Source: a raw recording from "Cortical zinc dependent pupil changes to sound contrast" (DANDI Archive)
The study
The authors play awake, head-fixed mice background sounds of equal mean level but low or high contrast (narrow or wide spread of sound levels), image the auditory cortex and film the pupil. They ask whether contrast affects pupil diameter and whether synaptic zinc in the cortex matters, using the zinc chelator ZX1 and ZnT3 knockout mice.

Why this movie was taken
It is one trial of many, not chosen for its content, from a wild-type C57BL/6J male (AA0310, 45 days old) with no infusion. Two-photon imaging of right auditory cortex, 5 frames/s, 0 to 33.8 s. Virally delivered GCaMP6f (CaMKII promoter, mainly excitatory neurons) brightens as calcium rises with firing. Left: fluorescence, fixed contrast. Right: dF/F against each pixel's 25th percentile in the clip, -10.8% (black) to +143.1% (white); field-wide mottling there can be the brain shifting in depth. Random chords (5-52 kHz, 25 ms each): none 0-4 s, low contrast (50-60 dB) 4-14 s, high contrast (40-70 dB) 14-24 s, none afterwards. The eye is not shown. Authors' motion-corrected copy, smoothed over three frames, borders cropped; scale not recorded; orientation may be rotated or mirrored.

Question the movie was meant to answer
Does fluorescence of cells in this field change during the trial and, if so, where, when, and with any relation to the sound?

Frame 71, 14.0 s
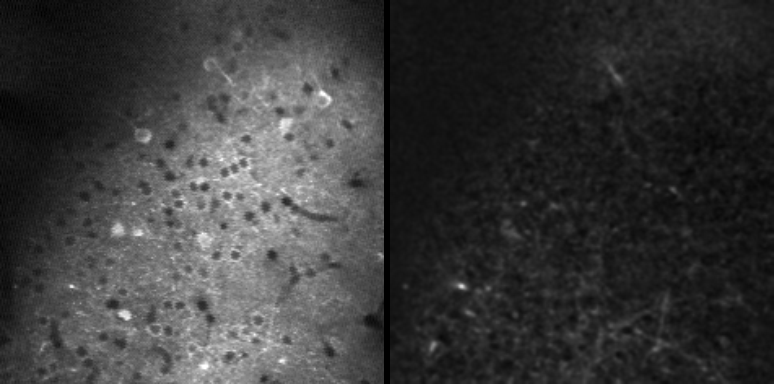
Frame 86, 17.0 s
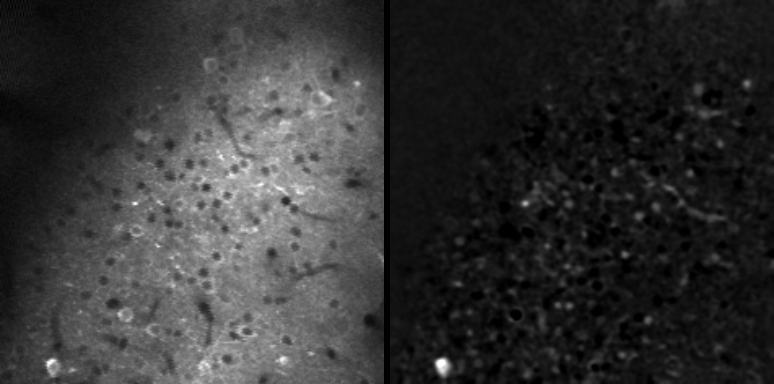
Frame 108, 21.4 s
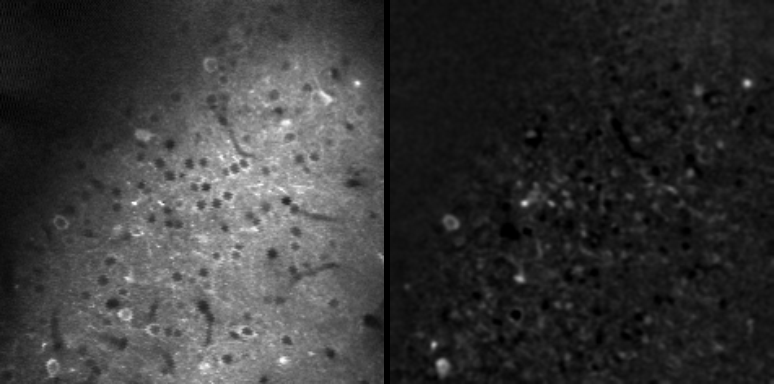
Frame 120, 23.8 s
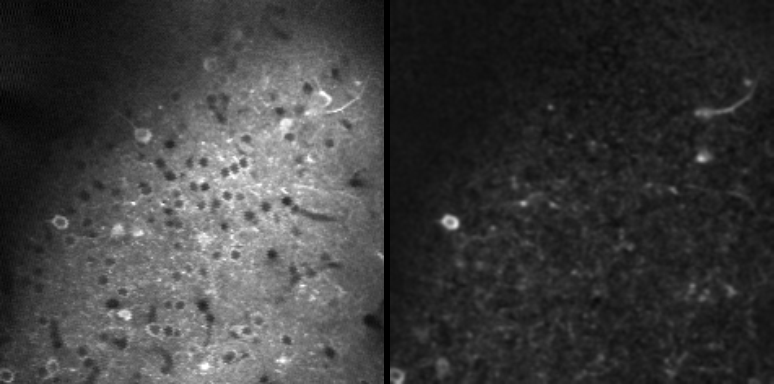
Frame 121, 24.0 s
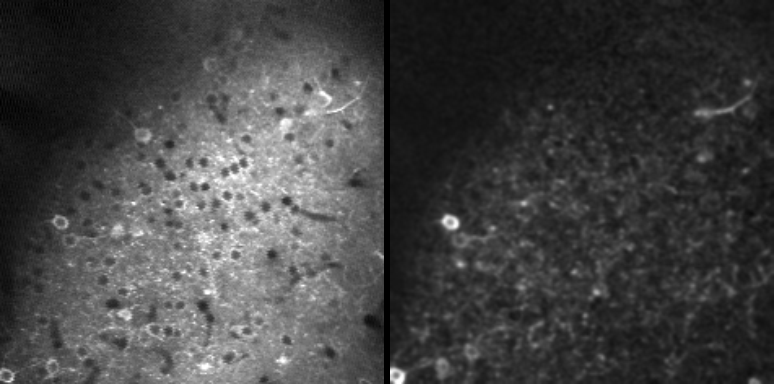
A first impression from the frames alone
A pair of puncta lights at the step to high contrast, stays raised through it, and is lost just after the chords stop. Seen: the two puncta are absent at 13.8 s, faint at 14.0 s and clear at 14.4, 15.4 and 16.4 s. They are part of a brighter clump at 17-21 s, reappear as a pair joined by an arch at 22.2-23.8 s, weaken at 24.0-24.2 s and are gone by 24.8 s. They are not evident in the sampled frames of low contrast or of either silence. The plane was nearly still at 14 s, so refocusing does not easily explain the onset. The notes do not follow this pair. Inference: an axon with boutons or a dendritic branch could have its calcium held up by stronger or more varied input at high contrast. The large depth shift at 17-21 s probably enhances the clump, so only the start and end of the interval are clean. One matching structure among hundreds could be chance.

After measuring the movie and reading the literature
One neuron's branches glow during high-contrast sound
In one trial from one mouse, two thin branches that probably belong to a single nerve cell in the hearing cortex lit up when the background sound became more varied and faded when it stopped, but barely responded to the less varied sound before it.

This is one probable neuron in one trial, and nothing available can test whether contrast drives it: repeat trials, the reverse order and level-matched sounds are missing, and 0 of 5 other animals gave a clear repeat.

What is seen is firm. Two spots, dark until 13.6 s, rise within one or two frames of the step to high contrast and start to fall within a frame or two of its end. At matched plane position the left spot reads 404-456 in high contrast and 30-51 outside, so refocusing did not make the edges. The left spot also gives a small brief rise around low-contrast onset. The right spot is lost to refocusing at 17-21 s, so unbroken activity is supported for the left only.

The first reader's clump at 17-21 s is mostly a cell body, ring-shaped with a dark nucleus, lying between the spots with processes towards both. Joining frames could fake such a link, so I repeated the test in single frames: the path between the spots beat every comparably bright control in 3 of 5 frames, those with the soma in view, and failed in 2 where it is mostly out of focus. The spots flicker together more than the left does with any distant spot in the first block, and all but 1 of 115 in the second. One cell with two branches is the likely reading, not proof.

How special is the timing? Of 121 active puncta, 3 (this pair and a weaker one) were held up only in high contrast, none only in low contrast, 6 in both sounds, but 14 only in the late silence. Shifting all traces in time matched the left spot in 1.0% of runs; the right spot alone is unremarkable, and other structures reach almost the same score at a time unrelated to contrast. Chance therefore keeps about 20%. More puncta were brighter in high than in low contrast (14 against 2), which time or arousal could also give. Simple arousal does not fit the pair, which goes dark while the pupil stays wide.

The display smoothing spreads the edges by a frame and was approximately undone; it cannot create a ten-second rise. The movie was one trial not chosen for content, but this pair was chosen from it.

Louder peaks are the simplest cause. Contrast-dependent firing is known: the nearest paper opened, PMC3133688, shows gain control and cites rate tuning to contrast. What is left as new is one mouse example seen in a neuron's branches. The source paper could not be read.

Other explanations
1. Louder peaks or spectral tuning (a mechanism inside the best explanation, about 60% of it): high contrast reaches 70 dB, low only 60 dB. Fits all timing; not separable here.

2. Chance timing of ongoing activity, about 20%. For: one trial, 121 active puncta, 14 held only in the late silence, equally strong blocks at other times. Against: both edges of A within about two frames; 1.0% in the shift test.

3. State or movement change near 14 s, about 10%. For: pupil rises strongly from 16 s, brain shifts at 17-21 s, and activity in the field moves over the trial: 14 of 121 puncta have mean high minus low above 100, 2 the reverse, which could be arousal or time. Against: the pair starts before the steep rise and stops while the pupil stays at 356-401%.

4. Refocusing, under 5% for the edges; it does distort 17-21.6 s.

5. Separate axonal boutons rather than branches of one cell, about 10% (about identity, overlaps with the above). Against: checks. For: the link is visible only when the plane is displaced.

6. Bleaching, saturation, display: excluded by a reversible local roughly tenfold change in punctum minus ring.

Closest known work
Nearest opened: PMC3133688, ferret auditory cortex, random chords switching contrast. Same: single units depend on contrast; it cites Barbour & Wang 2003 (not opened) for mean firing rate tuned to spectral contrast in auditory cortex. Differs: gain falls at high contrast; no neurites or 10 s hold in the passages read. Left as new: only an example in an awake mouse, in the neurites of one probable neuron, through one 10 s block.

PMC6230796 (opened): mouse cortex, smaller receptive-field coefficients at high contrast; gain, not a cell switched on.

PMC10412650 (opened): mouse cortex, 3 s contrast alternation, gain dynamics.

PMC4978722 (opened): sustained activity to 30 s tones, field potentials, anaesthetized rat; no contrast, no single cell.

PMC7459331 (opened): sparse bursting cells for trained brief chords.

PMC7318612 (opened): depth shifts mimic change in small structures; the artefact tested here.

PMC6965083 (abstract opening only): contrast gain control in thalamus and midbrain.

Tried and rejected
Refocusing as cause of the edges: rejected. Generic sound response: rejected by near-absence in low contrast and by y190 x282. Pupil-linked arousal as sole cause: offset while pupil is wide. Repeat in 285: looked promising, not counted. My first path test (193 controls) is not decisive alone: it used a maximum projection over shifting depth and controls not matched for end brightness; replaced by a check. The blind-scan ranking is not a significance test; replaced by the shift test, which bridges the depth excursion by interpolation. First scan returned nothing, rerun in 20-21. A check carried state across the excursion; its durations are approximate.

